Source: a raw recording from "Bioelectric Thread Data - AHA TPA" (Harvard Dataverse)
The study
Fibrin threads seeded with human iPSC-derived cardiomyocytes (WTC-GCaMP6f line) are meant to carry excitation between pieces of heart tissue. One isolated, Langendorff-perfused healthy rat heart received three sutures in turn and was filmed in repeated, non-independent trials, to test whether threads can be delivered by suturing.

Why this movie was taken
It is a trial with suture 3 in the left ventricle, view logged as "OtherSide", with no stimuli on the trigger channel; other trials were paced. Left: raw fluorescence, grey (inferred green camera, gamma 0.7). Right: dF/F, 0-10%, square-root scale, black-purple-orange-pale yellow, against a running 4 s resting baseline, lightly smoothed and damped in dim areas. The signal mixes GCaMP6f calcium (human cells only) with a weak di-4-ANEPPS voltage signal from the rat heart (1-2%, brightening on depolarisation). Whole recording, 0-16.38 s: 546 frames of 30 ms, averaged from 1 ms frames, so fast spread is blurred. About 33 µm per pixel before 3x enlargement (last logged field). Motion is uncorrected: edge or texture flicker may be movement, and glow beside tissue scattered light. Use of a contraction blocker is not recorded. No label identifies structures in the frames.

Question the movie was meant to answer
Without pacing, does fluorescence change in the field, where and when, and can any change be told from movement?

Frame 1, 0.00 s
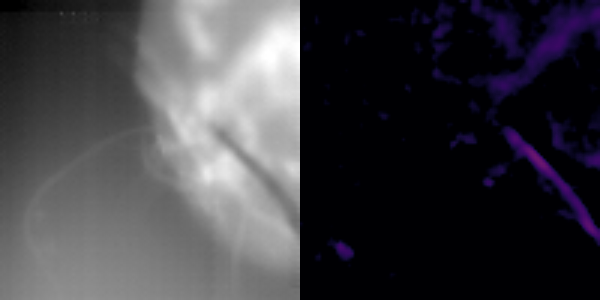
The rat ventricle is a sheet of electrically coupled muscle, kept alive by coronary perfusion. In such hearts, gap junctions normally pass each action potential from cell to cell, and calcium entry and release then trigger contraction. At the speeds mapped in rat left ventricle, about 0.3 m/s across the fibres and 0.6 m/s along them [PMC4773605], the wave would cross this field of roughly 3 mm in about 5-12 ms, within one averaged frame. Threads carrying human cardiomyocytes are meant to offer another path for excitation. Those cells can also beat spontaneously, and their GCaMP6f would report calcium rises lasting many frames, whereas di-4-ANEPPS gives only a weak voltage signal from the rat muscle. With no stimulus, the trial asks what activity the preparation generates itself.

The heart is bright against the bath. A faint loop leaving its edge is probably suture or thread, while the dark line across the tissue could be thread, an instrument or a vessel. Fluorescence is already slightly above baseline along that line, in a band across the muscle and in a small spot beside the free loop. The spot might be human-cell calcium, but the match to the dark line's shape favours bright tissue shifting against a dim structure. The heart may therefore be moving already, but one frame cannot establish excitation, rhythm or thread-to-heart coupling.

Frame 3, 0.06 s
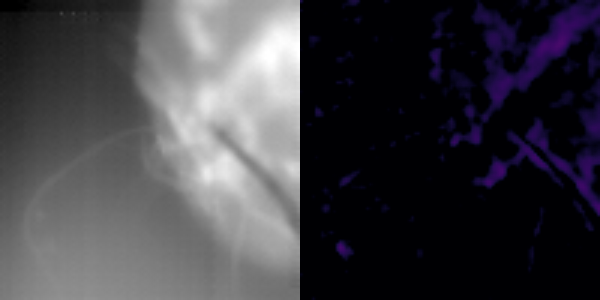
The rat ventricle probably fires an action potential here without any stimulus. A weak brightening spreads through the muscle on both sides of the dark line at 0.03 s, strongest in the upper muscle, and has mostly faded by 0.06 s. Rat ventricular action potentials are known to be this brief, so di-4-ANEPPS could rise and fall within a frame or two, whereas GCaMP6f calcium in human cells should last much longer. The bath does not brighten with the tissue, which argues against lamp flicker, but a single flash needs repeating. Its origin and direction are lost in the averaging.

The signal along the dark line behaves differently: one band splits into two thin flanking strips, as expected if the structure shifts against bright muscle. Because that band was present before the flash, it may reflect leftover motion from an earlier beat. The spot beside the loop hardly changes, so it shows no calcium transient yet.

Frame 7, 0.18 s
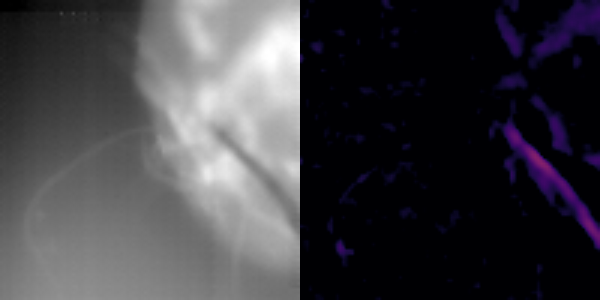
The ventricle should be contracting by now, since in rat muscle calcium release and cross-bridge force outlast the brief action potential seen at 0.03 s, but the movement here cannot be pinned on it. The signal along the dark line becomes a single band by 0.09 s, strengthens until about 0.15 s and holds to 0.18 s. The band hugs the line's lower flank, as if the dim structure were moving off brighter tissue; the matching dimming on the other side would not be displayed. The heart shifts sideways by only about 3 µm, away from the bath. The timing would suit contraction, but the line's signal was already changing before the flash, so the heart was moving before this beat could produce force. A slight swing of the whole suspended heart would look the same.

A GCaMP6f transient in human cells could rise and persist similarly, so timing alone cannot exclude one if the line is thread. However, narrow strips elsewhere in the muscle appear over the same frames, favouring shared movement. The remaining upper-muscle band also lasts too long for a rat action potential alone, so part of it is probably shifting texture. The spot beside the loop still shows no clear transient.

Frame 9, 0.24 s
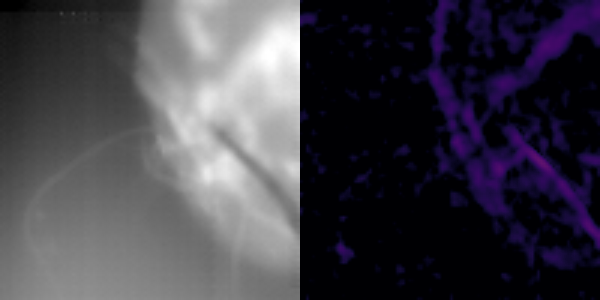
The heart reverses its direction of movement here, swinging back toward the bath by about 3 µm between 0.18 and 0.24 s. The signal along the dark line nearly holds through 0.21 s, then weakens and narrows by 0.24 s, as expected if the dim structure is moving back over brighter tissue. In that same 30 ms step a new strip follows the heart's free border, while the upper-muscle band extends down toward it. An outline this narrow suggests bright muscle moving outward over darker bath; depolarisation would be expected to brighten the wall more evenly. Relaxation could produce such a return, but so could a swing of the whole heart.

No second action potential accompanies it: once movement is allowed for, the muscle's overall brightness stays flat, so the faint patches at 0.24 s are texture shifting with the heart. The fading line signal cannot by itself exclude decaying human-cell calcium. The spot near the loop briefly stretches along its curve at 0.21 s, then shrinks back, which favours movement or flicker over a sustained GCaMP6f transient.

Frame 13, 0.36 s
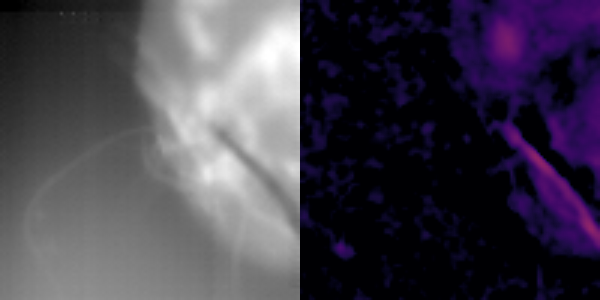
The ventricle fires again without a stimulus. At 0.36 s, muscle on both sides of the dark line brightens within one frame while the bath does not, as at 0.03 s. The 330 ms between flashes would mean about 180 beats per minute, slow but plausible for an isolated rat heart.

The border and texture strips hold through 0.30 s and largely fade by 0.33 s, as the heart swings outward over the bath and then returns. The line's signal strengthens at 0.33 s, before the flash, so this movement cannot be contraction triggered by it; late relaxation, filling or a swing of the whole heart is possible. The flash is also uneven, with its strongest focus beside a bright streak in the muscle. That focus was also strongest at 0.03 s, when the heart lay in a slightly different position, which favours uneven dye or tissue over movement.

A thin trace along the free loop at 0.30-0.33 s is probably displacement. The spot beside the loop stays nearly constant, showing no GCaMP6f transient.

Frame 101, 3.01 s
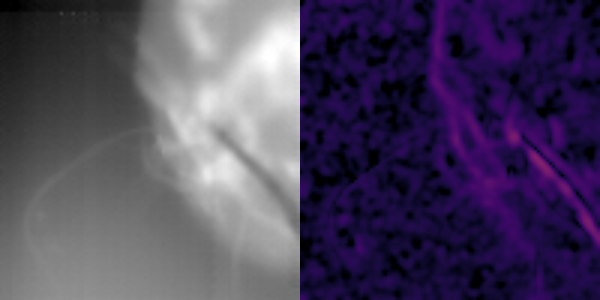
The rat ventricle is still firing without a stimulus, and in this cycle the heart moves just after it is excited. At 2.70 s the muscle on both sides of the dark line flashes with the same strongest focus as at 0.36 s, and the diffuse glow has largely faded by 2.74 s. Those flashes are 2.34 s apart, fitting seven beats of about 330 ms, or roughly 180 per minute.

Movement follows the flash here: signal switches to the line's upper flank by 2.74 s, while border, texture and loop strips peak near 2.83 s, then subside. By 2.92 s the lower-flank band returns, and at 3.01 s it resembles the state before the flash. The excursion is small, about 6 µm toward the bath and back. Contraction could cause it, but the 0.33 s movement came before its flash, so one cycle in this order does not show that the beat drives the swing. A changing baseline can alter which edge appears. The bath has itself brightened by about 1% since the start, so its higher background is not tissue activity.

The loop's brief trace could include GCaMP6f calcium, but its timing with the strips favours pulling by the heart.

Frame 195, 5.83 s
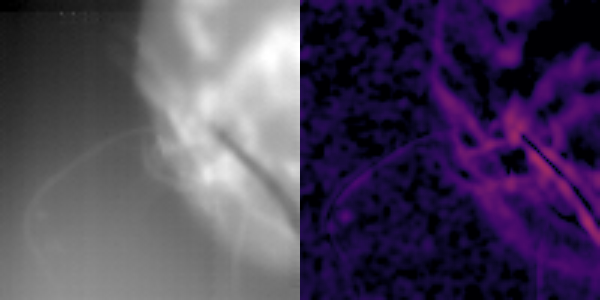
The rat heart is still firing and moving rhythmically without a stimulus, but the link between movement and excitation now looks insecure. Muscle brightens for about one frame near 5.71 s, nine intervals of 334 ms after the 2.70 s flash, so spontaneous firing near 180 beats per minute persists.

Border strips and the line's upper-flank band, however, are already building at 5.56-5.59 s and are strong by 5.65 s, before that flash. The order seen at 2.70 s is therefore reversed in this cycle, and the swing of about 13 µm is too early to be contraction set off by the 5.71 s beat. The wall might bulge in diastole, then retract after excitation by 5.83 s. Alternatively, another rhythm, such as atrial beating, pump pulsation or swinging of the suspended heart, might drive the motion.

The loop's trace shifts from one edge to the other as its neighbouring spot fades and returns with the cycle. That favours displacement; no separate GCaMP6f transient can be identified.

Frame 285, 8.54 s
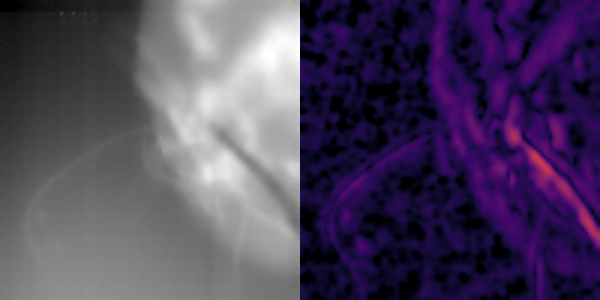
The rat ventricle fires again at 8.39 s, while the heart is already near the outward end of a swing. Muscle brightens diffusely on both sides of the line for that one frame, with the usual upper focus, and the extra glow has gone by 8.42 s. That is eight intervals of 335 ms after the 5.71 s flash, so the beat near 180 per minute has continued.

The movement starts earlier. The signal on the line's lower flank is strongest near 8.27 s; border and texture strips then grow from 8.30 s and peak at 8.39-8.42 s, with the signal now on the upper flank. By 8.54 s the heart has returned to its earlier position. Because the swing begins about 90 ms before the flash, as at 5.71 s, this beat cannot have caused it. An earlier beat, filling or a separate mechanical rhythm remains possible. A slight glow at 8.27 s has no matching voltage rise and is best read as position or noise.

The free loop's trace sharpens and fades with the border strips, while nearby muscle dims beside brightening strips. Both favour displacement, with no separable GCaMP6f transient and no evidence of thread-to-heart conduction.

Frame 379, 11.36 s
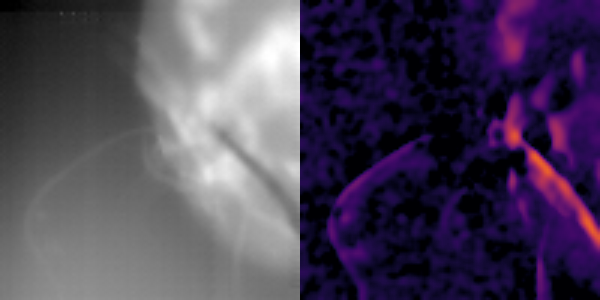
The rat ventricle fires twice here without a stimulus, at 11.03 and 11.36 s, and the first excitation comes before most of the movement. At 11.03 s a weak, even glow covers muscle that was dark at 11.00 s, while the wall has barely moved; by 11.06 s the border is moving too. Border and texture strips then grow, peak near 11.18 s with the signal on the line's upper flank, and subside by 11.30 s. The heart has swung about 23 µm outward over the bath and back.

At 11.36 s the heart is back in its 11.00 s position, yet muscle beyond the line glows where it was dark. Matched position makes displacement a weak explanation, so this is the next action potential, 0.33 s after the last, or 180 per minute.

This order, flash then swing, would suit contraction, but it is the opposite of 5.71 and 8.39 s. The swing therefore does not keep a fixed place in the beat. A mechanical rhythm close to the heart rate, such as swinging of the suspended heart or pump pulsation, fits that drift better than contraction alone.

The loop's trace swaps edges as the heart swings, and its spot disappears and returns in step, favouring traction over a GCaMP6f transient.

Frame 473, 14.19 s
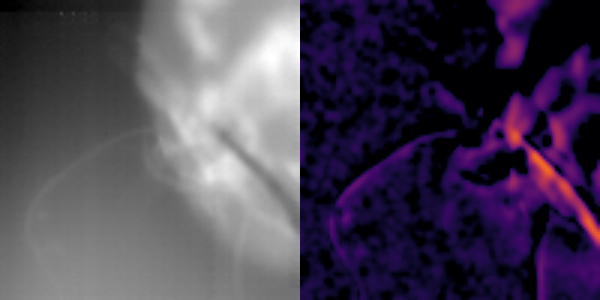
The rat ventricle fires at 14.04 s, just as the heart nears the outward end of a large swing. For that one frame the muscle on both sides of the line brightens above the levels at 14.01 and 14.07 s, as expected for di-4-ANEPPS reporting a brief depolarisation. The beat fits 180 per minute, counted on from 11.36 s.

The swing again starts first. The heart moves outward from 13.92 s, the strips peak near 14.04-14.07 s as signal moves to the upper flank, and by 14.19 s the heart has recoiled past its 13.89 s position. The lighter muscle at 13.95 s belongs to this movement and not to depolarisation. Successive rests differ, and at 13.89-13.92 s lower-flank signal coexists with lower-border strips. The heart also lies slightly lower along its own length than at 11.36 s, which could leave those strips bright. Changes in suspension, perfusion or filling could shift the rest position.

The lower wall glows faintly at 14.19 s; a shifted resting position or the running baseline is likelier than GCaMP6f calcium. The loop's trace and spot again change with the heart, giving no separate calcium transient or evidence of conduction.

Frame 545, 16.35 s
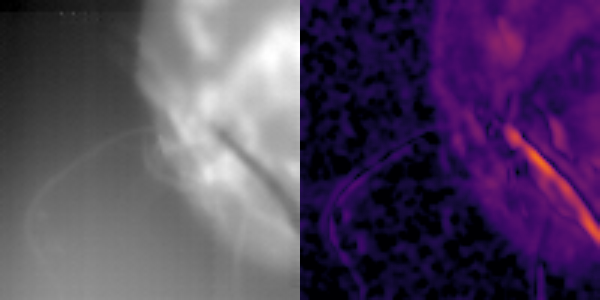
The rat ventricle fires spontaneously at 16.02 s and again at 16.35 s, giving the cleanest voltage signals of this interval. At 16.35 s the muscle brightens on both sides of the dark line, out to the heart's border, while the bath does not. The strips marking movement barely change from 16.29 s, so displacement or lamp flicker explains the glow poorly; di-4-ANEPPS reporting near-synchronous depolarisation fits better. The strongest focus matches 0.36 and 2.70 s although the heart is almost still, which points to uneven dye or tissue there more than to movement. The recording ends too soon to show any contraction that follows.

After the 16.02 s flash, border and texture strips grow until about 16.14 s and soften slowly, but the line's signal stays mainly on its lower flank. The sideways swing is only about 5 µm, against about 23 µm at 11.18 s, so firing continues regularly whether or not the heart swings far. The large swing is therefore not a necessary part of each beat, and contraction itself displaces this region little.

The loop and its spot do not brighten with the muscle, so neither shows a distinct GCaMP6f transient or evidence of thread conduction.

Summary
In a perfused rat ventricle, gap junctions pass action potentials between muscle cells, and the calcium rise that follows drives contraction. Without stimuli, this heart fired throughout. With movement allowed for, muscle brightened 50 times, every 0.333 s from 0.03 to 16.35 s (180 per minute), with no beat missing. Each flash is about 0.5% over most of the muscle and 1.3% at an upper focus, and absent from the bath. It has gone within about 50 ms, as expected for di-4-ANEPPS over rat action potentials, which last about 42 ms to 90% repolarisation in isolated hearts [PMC4848716]. Across the visible muscle it starts within a few milliseconds, with no secure direction.

The large movement is a second rhythm. The whole heart sways sideways about every 0.35 s (171 per minute), by 5 to 30 µm on the logged scale, border and interior together, while the free loop follows about one frame later. The sway falls before, on or after the flash, as at 5.71, 8.39, 14.04 and 11.03 s, with no fixed phase over the 50 beats. A much smaller lengthwise shift, about 2 µm, does follow each flash within 100 ms and is probably contraction. The heart also creeps slowly along its length and steps back near 6.7 and 14.8 s; the dark gap in the kymograph at 14.9-15.3 s is that displacement, and firing continues through it.

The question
Largely answered. Fluorescence changes without pacing in two ways that can be told apart. Brief, even flashes over the muscle are voltage. Strips on the border, texture, dark line and loop are movement. No action potential occurs at 0.24 or 8.27 s; the glow at 11.36 s is a real beat. The loop, its spot, the dark line and the muscle show no calcium transient as large as 1%, a size that would have been detected with the time course of human-cell calcium seen in a paced trial of this suture in another view, where it rose by tens of percent and lasted about 0.36 s at half height. This does not show whether the thread was alive or coupled, since it may be hidden, silent or out of view.

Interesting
1. Sway and heartbeat are close in rate but unlocked, so their order drifts. Two further trials of this view also show firing at 180 per minute with a sway of changing rate and size. A heart swinging on its cannula, or pump pulsation, is likelier than contraction. High confidence that they are separate, low for the cause; record ECG, perfusion pressure and pump phase together.

2. The step along the heart's length recurs about every 8.1 s here and in both further trials. Such regularity suggests the perfusion or bath system, such as a filling and emptying cycle, more than the heart. Moderate confidence; log bath level and flow.

3. The same upper-muscle focus is strongest in many flashes and stays about twice as bright as most muscle with movement allowed for. Uneven dye or thicker viable muscle is likelier than early activation, because its onset is not clearly earlier than elsewhere. Moderate confidence; the 1 ms frames, a contraction blocker and ratiometric imaging would test this.

